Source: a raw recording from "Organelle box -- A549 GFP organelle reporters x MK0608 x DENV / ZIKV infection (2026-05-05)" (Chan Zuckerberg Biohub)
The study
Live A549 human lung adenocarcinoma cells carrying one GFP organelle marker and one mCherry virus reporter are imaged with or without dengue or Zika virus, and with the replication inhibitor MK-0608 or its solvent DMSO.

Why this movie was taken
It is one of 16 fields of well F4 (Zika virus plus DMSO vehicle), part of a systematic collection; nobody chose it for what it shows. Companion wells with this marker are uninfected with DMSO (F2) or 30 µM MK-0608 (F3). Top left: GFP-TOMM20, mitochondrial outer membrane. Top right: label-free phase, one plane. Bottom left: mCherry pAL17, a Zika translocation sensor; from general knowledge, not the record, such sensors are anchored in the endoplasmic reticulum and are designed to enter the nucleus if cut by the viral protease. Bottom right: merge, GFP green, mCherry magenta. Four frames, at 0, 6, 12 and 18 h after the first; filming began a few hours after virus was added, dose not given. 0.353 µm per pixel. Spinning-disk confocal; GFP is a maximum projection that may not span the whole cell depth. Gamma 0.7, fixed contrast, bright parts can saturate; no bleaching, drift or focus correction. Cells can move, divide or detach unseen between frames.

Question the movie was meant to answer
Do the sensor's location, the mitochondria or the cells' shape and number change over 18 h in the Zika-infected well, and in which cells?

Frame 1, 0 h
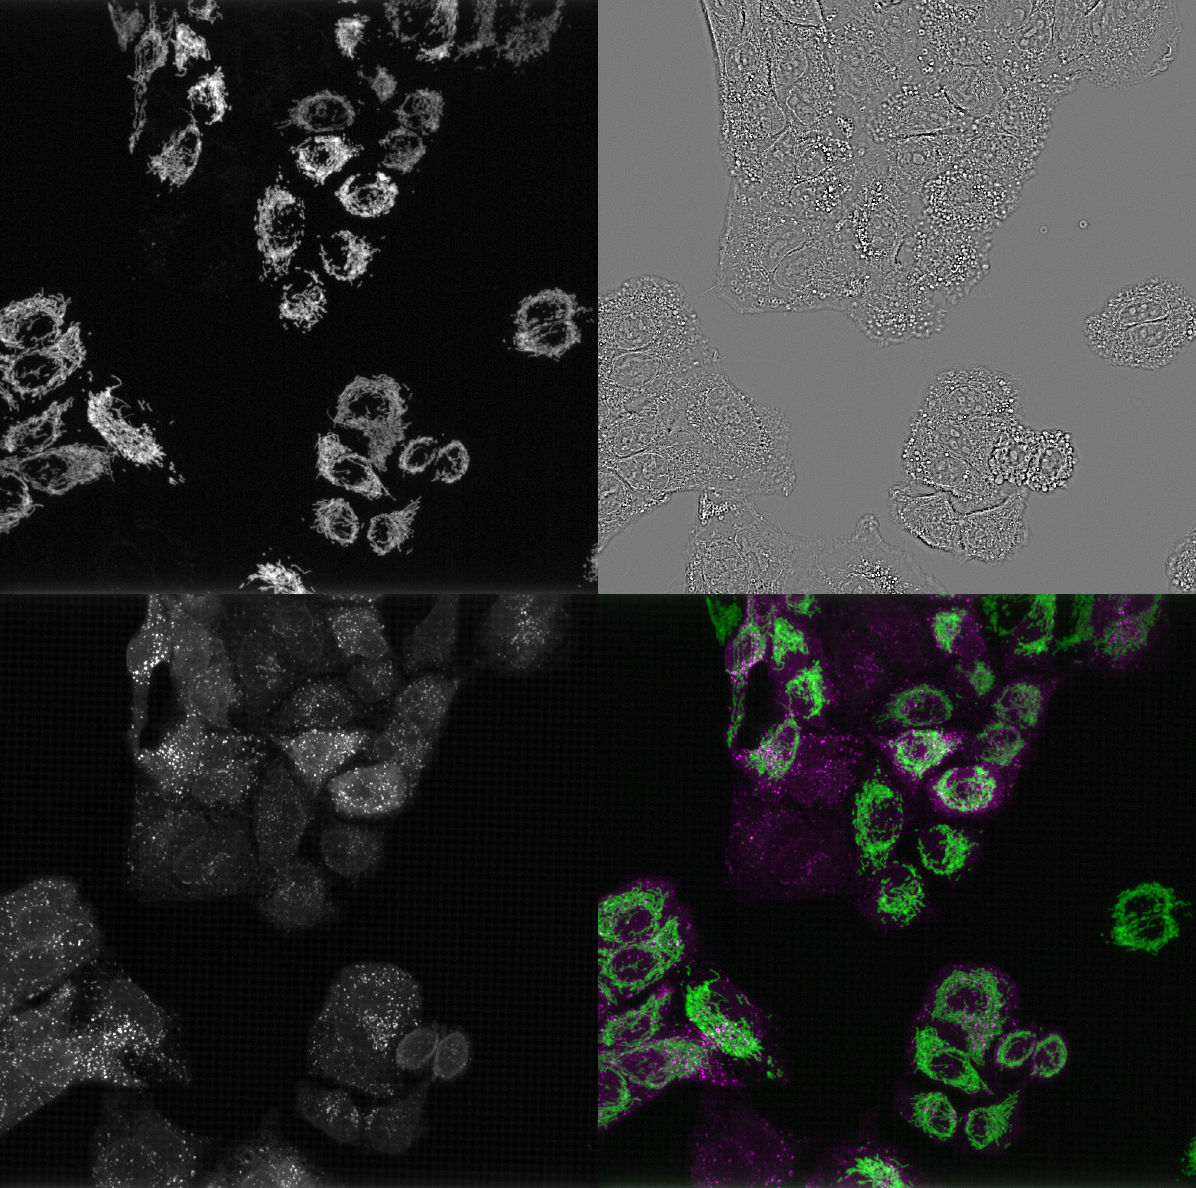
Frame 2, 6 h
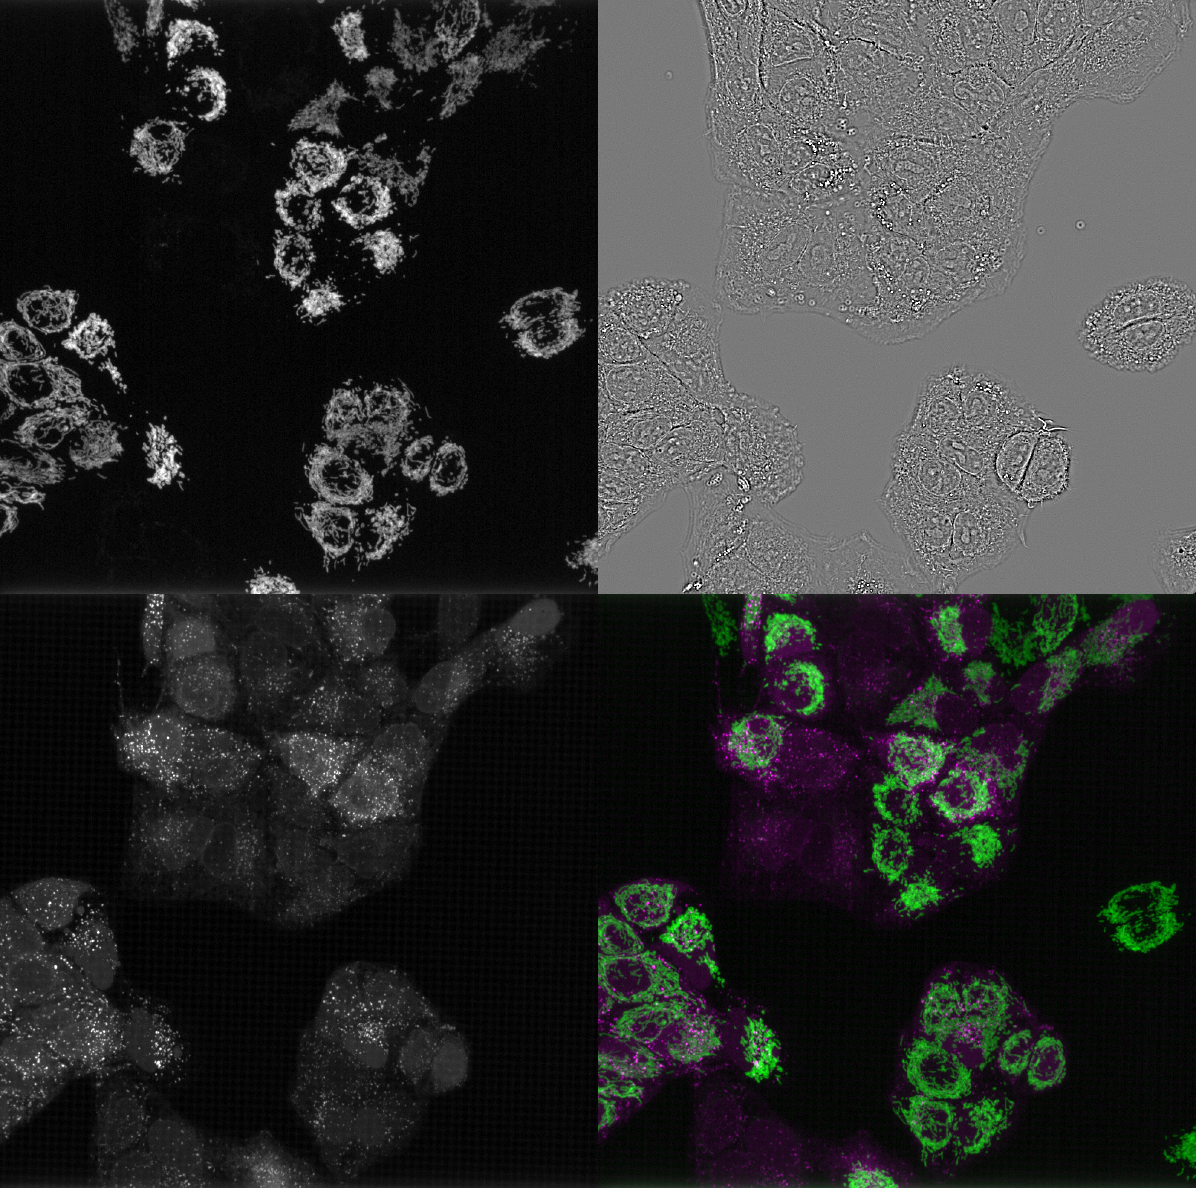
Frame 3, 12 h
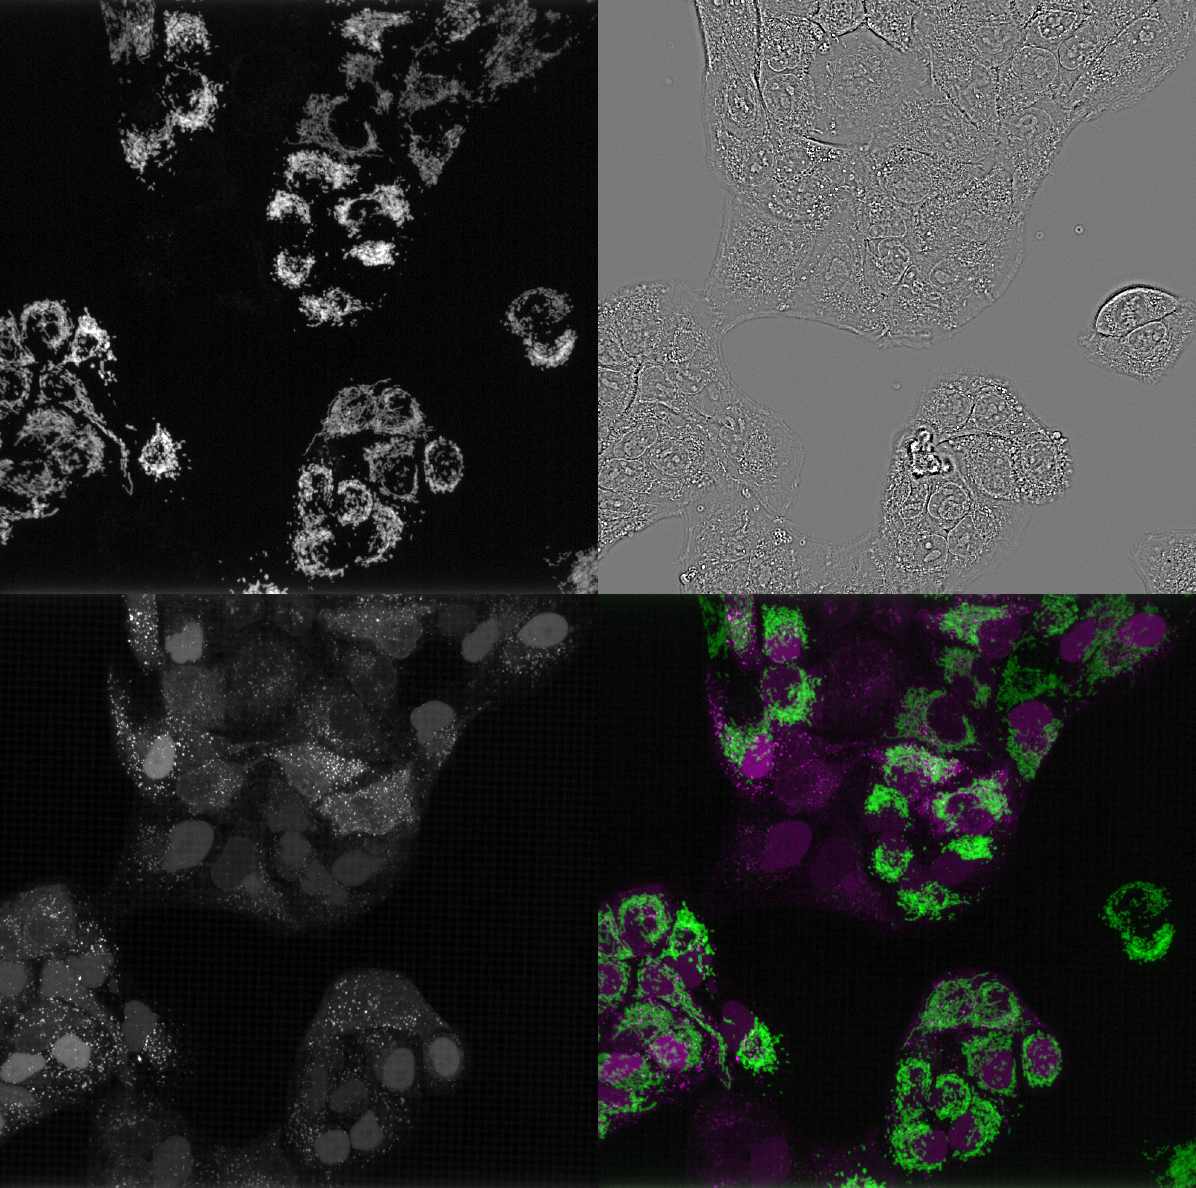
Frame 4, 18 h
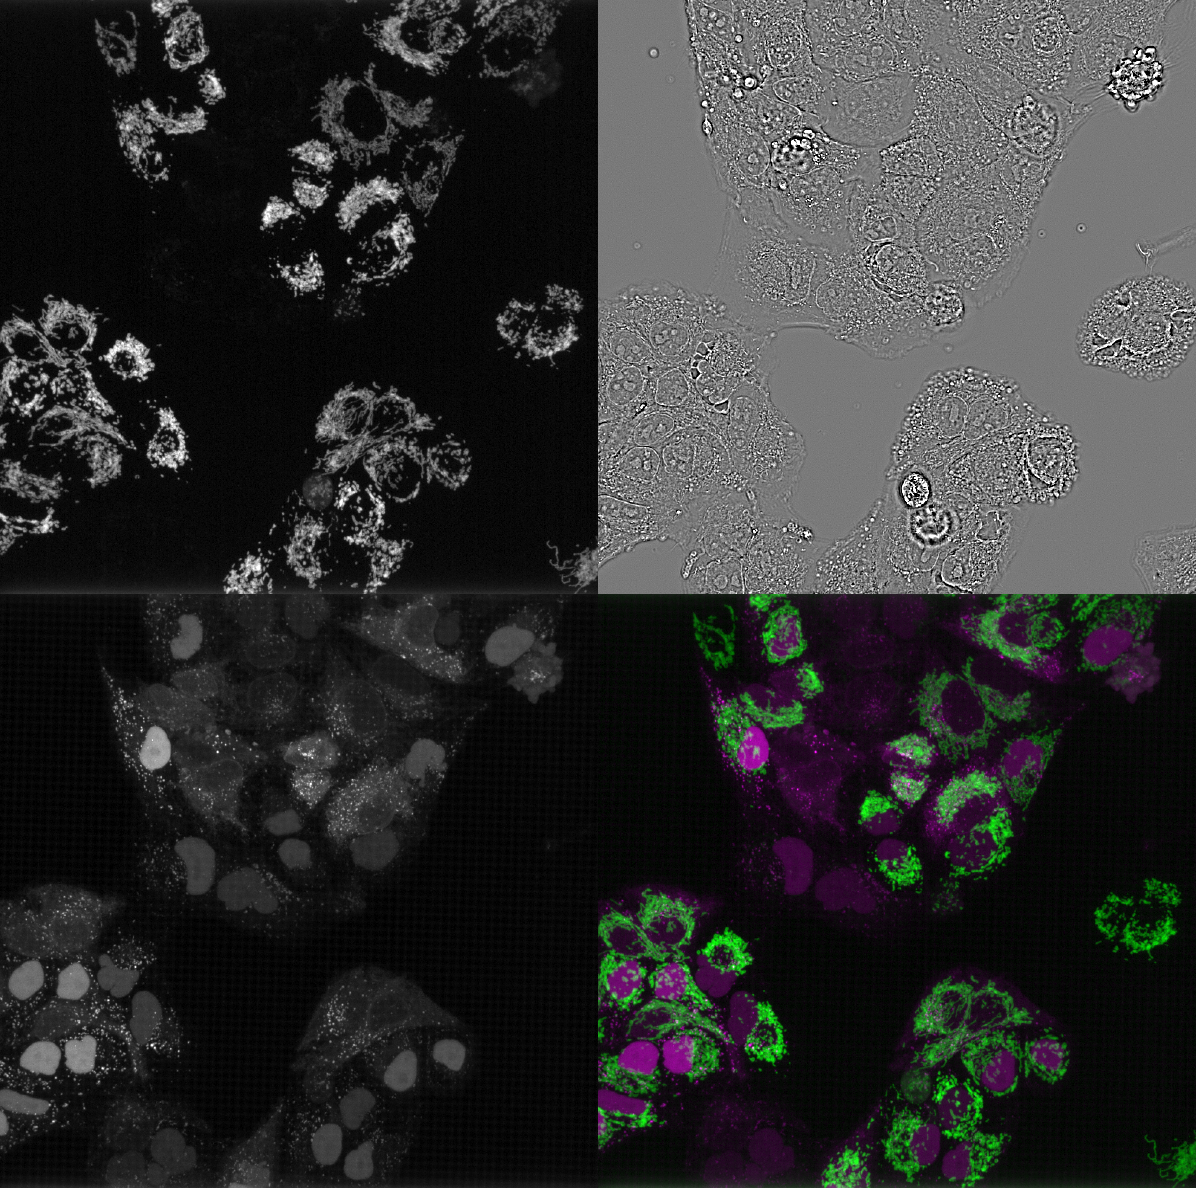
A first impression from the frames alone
Sensor state looks matched within probable sister pairs and different between pairs. Seen: the upper pair of the lower cluster replaces one mitochondrial ring by 6 h, and both cells stay without distinct nuclear mCherry to 18 h beside positive neighbours. The two TOMM20-bright cells that replace one elongated cell at the left island's edge both become positive, to similar levels. Inside that island four similarly bright nuclei sit as two close pairs at 18 h, two of them bright by 12 h and two filling later. Inference: if infection precedes division, both daughters inherit replication sites and would cleave on the same clock; a refractory or uninfected mother would give two negative daughters. Shared local exposure or shared sensor level could look the same, and the kinship of the four inner nuclei is unknown.

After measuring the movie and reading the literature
Likely sister cells show similar Zika-sensor states
In 9 probable sister pairs from four fields of one Zika-treated well, sisters looked more alike in infection-sensor level than their neighbours in 8 pairs, but only 5 beat their single most similar neighbour, and an automated test of neighbouring positive cells was at chance in three of the four fields, so inherited infection remains untested.

A cell that divides after taking up virus could hand infection to both daughters, which should then switch on an infection sensor together. The deciding tests come first: onset timing and virus staining cannot be run on these four frames, a blinded comparison with equally close non-sisters was not run, and the nearest automated substitute failed. Mutual nearest positive nuclei were alike in the main field but at chance in three of three replicate fields, pooled p=0.25.

The described pairs are nonetheless there. In the lower cluster one mitochondrial ring becomes two by 6 h and neither nucleus fills by 18 h (47 and 40), while cluster neighbours reach 92-184. At the left island's edge one TOMM20-bright cell is replaced by two equally bright cells, and both fill, to 139 and 118. The inner nuclei form an earlier and a later pair, with a negative cell between; their kinship is not shown.

I then kept only the nine pairs in which one cell was followed to two: two here, seven in replicates. Sister levels differ by 0.20 log2 units against 0.88 for neighbours. The sister is closer than the median neighbour in eight of nine, but closer than the best neighbour in only five of nine. Corrected for surrounding sensor, four of nine. On/off agreement runs from nine of nine to six of nine depending on the cut. I chose pairs and neighbours by eye, neighbours lie farther away, and all infected fields are one well.

Several causes would give this likeness. Sensor amount is inherited: one uninfected mother at 124 gave daughters at 118 and 106. It does not set on or off, since cells that stay negative carry as much sensor as cells that turn on. Splitting of cleaved sensor does not fit the edge pair, whose mother was negative. Shared exposure and selection by eye remain open. Projection could alter levels or hide overlapping nuclei and cannot be tested without the z stack.

Seen: levels and one-to-two replacement. Inferred: kinship. Untested: infection before division and a shared clock. I give inherited infection 20%.

The record has no paper. A similar ER-anchored sensor times dengue protease cleavage in single cells (PMC9640912). Sister likeness is known under cisplatin, with distance controlled (PMC6299096), and in A549 under a toxin (PMC6039982). A flavivirus sister comparison was not found in ten searches, but this movie does not establish one. Needed: 10-15 min lineage tracking, blinded, with distance-matched non-sisters and sensor normalisation.

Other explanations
1. Choice by eye plus high prevalence of positives (about 35%). For: unblinded; automated test at chance in 3 of 3 replicates; threshold-dependent agreement; neighbours agree in state in 28 of 46 comparisons at cut 1.6. Against: level difference 0.20 against 0.88 in followed pairs.

2. Inherited sensor amount (about 25% as main cause). For: an uninfected mother at 124 gave daughters at 118 and 106, neighbours 68 and 63 (one division); normalising to ring weakens the likeness. Against for on/off: at 6 h stay-negative cells carry 81-100 beside inner cells at 79-139 that turn on, and a negative pair at 66 exceeds a positive pair at 54.

3. Shared local exposure (about 15%). For: sisters are closer together than most comparison neighbours. Against: a negative cell between the inner pairs; uninfected sensor correlates only 0.15-0.17 at 40-55 px, which bears on sensor, not on virus.

4. Splitting of already cleaved sensor at mitosis (about 5%). Against: the edge pair fills after separation. Not excluded for late divisions.

5. Projection or display. GFP is a maximum projection that may not span the cell; the mCherry projection is not stated. Overlapping cells and nuclear height could change absolute levels, pair similarity and the ring value, and could hide a nucleus (an extra nucleus without its own ring lies in the lower cluster). No z data to test this. It is unlikely to create opposite outcomes in one frame. Gamma was inverted; saturation negligible; fixed contrast; 6 h sampling hides divisions and swaps.

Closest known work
Nearest overall: PMC9640912 (opened, passages read). ER-anchored, flavivirus-protease-cut reporter entering the nucleus in DENV-infected U2OS cells, every 20 min, from about 8 h. Same sensor principle; different virus and line; no sister comparison in the passages returned.
PMC6299096 (opened, passages): sister cells share fate under cisplatin, and equally distant unrelated cells do not. Same logic with the control missing here; no virus.
PMC6039982 (opened, passages): A549 sisters tend to die by the same mode under a toxin. Same line; no virus.
PMC5676043 (opened, passages): herpes simplex virus 1; cell-cycle position, velocity and density predict viral gene expression; division after infection goes with slower expression. No sister concordance in the passages returned.
PMC5697845 (opened by keyword only): DENV protease sensor; no match for daughter or division terms.
Left as possibly new: sister concordance for a flavivirus sensor, not found in ten searches of open titles and abstracts, and not established here.

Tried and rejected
Loose segmentation: 22-27 'positives' per frame in the uninfected field, so its pooled p=0.003 was discarded.
Strict segmentation: 18-25 calls per infected field at 18 h against 3 in uninfected F2_4 (7, 6, 2, 3 over time, so false calls early); no replicate-wide matching; blind to negative cells and to kinship.
On/off agreement as a test: rejected as decisive because it holds fully only at one cut.
Hand-set p=5e-6: not relied on; duplicate time points, unfollowed kinship and best-of-two neighbour scoring.
Middle cells of the lower cluster: tracking ambiguous, not used.
F4_3 mitotic pair: one of the two nuclei is not clearly seen at 18 h, beside debris, so sensor likeness need not mean shared survival; one case.

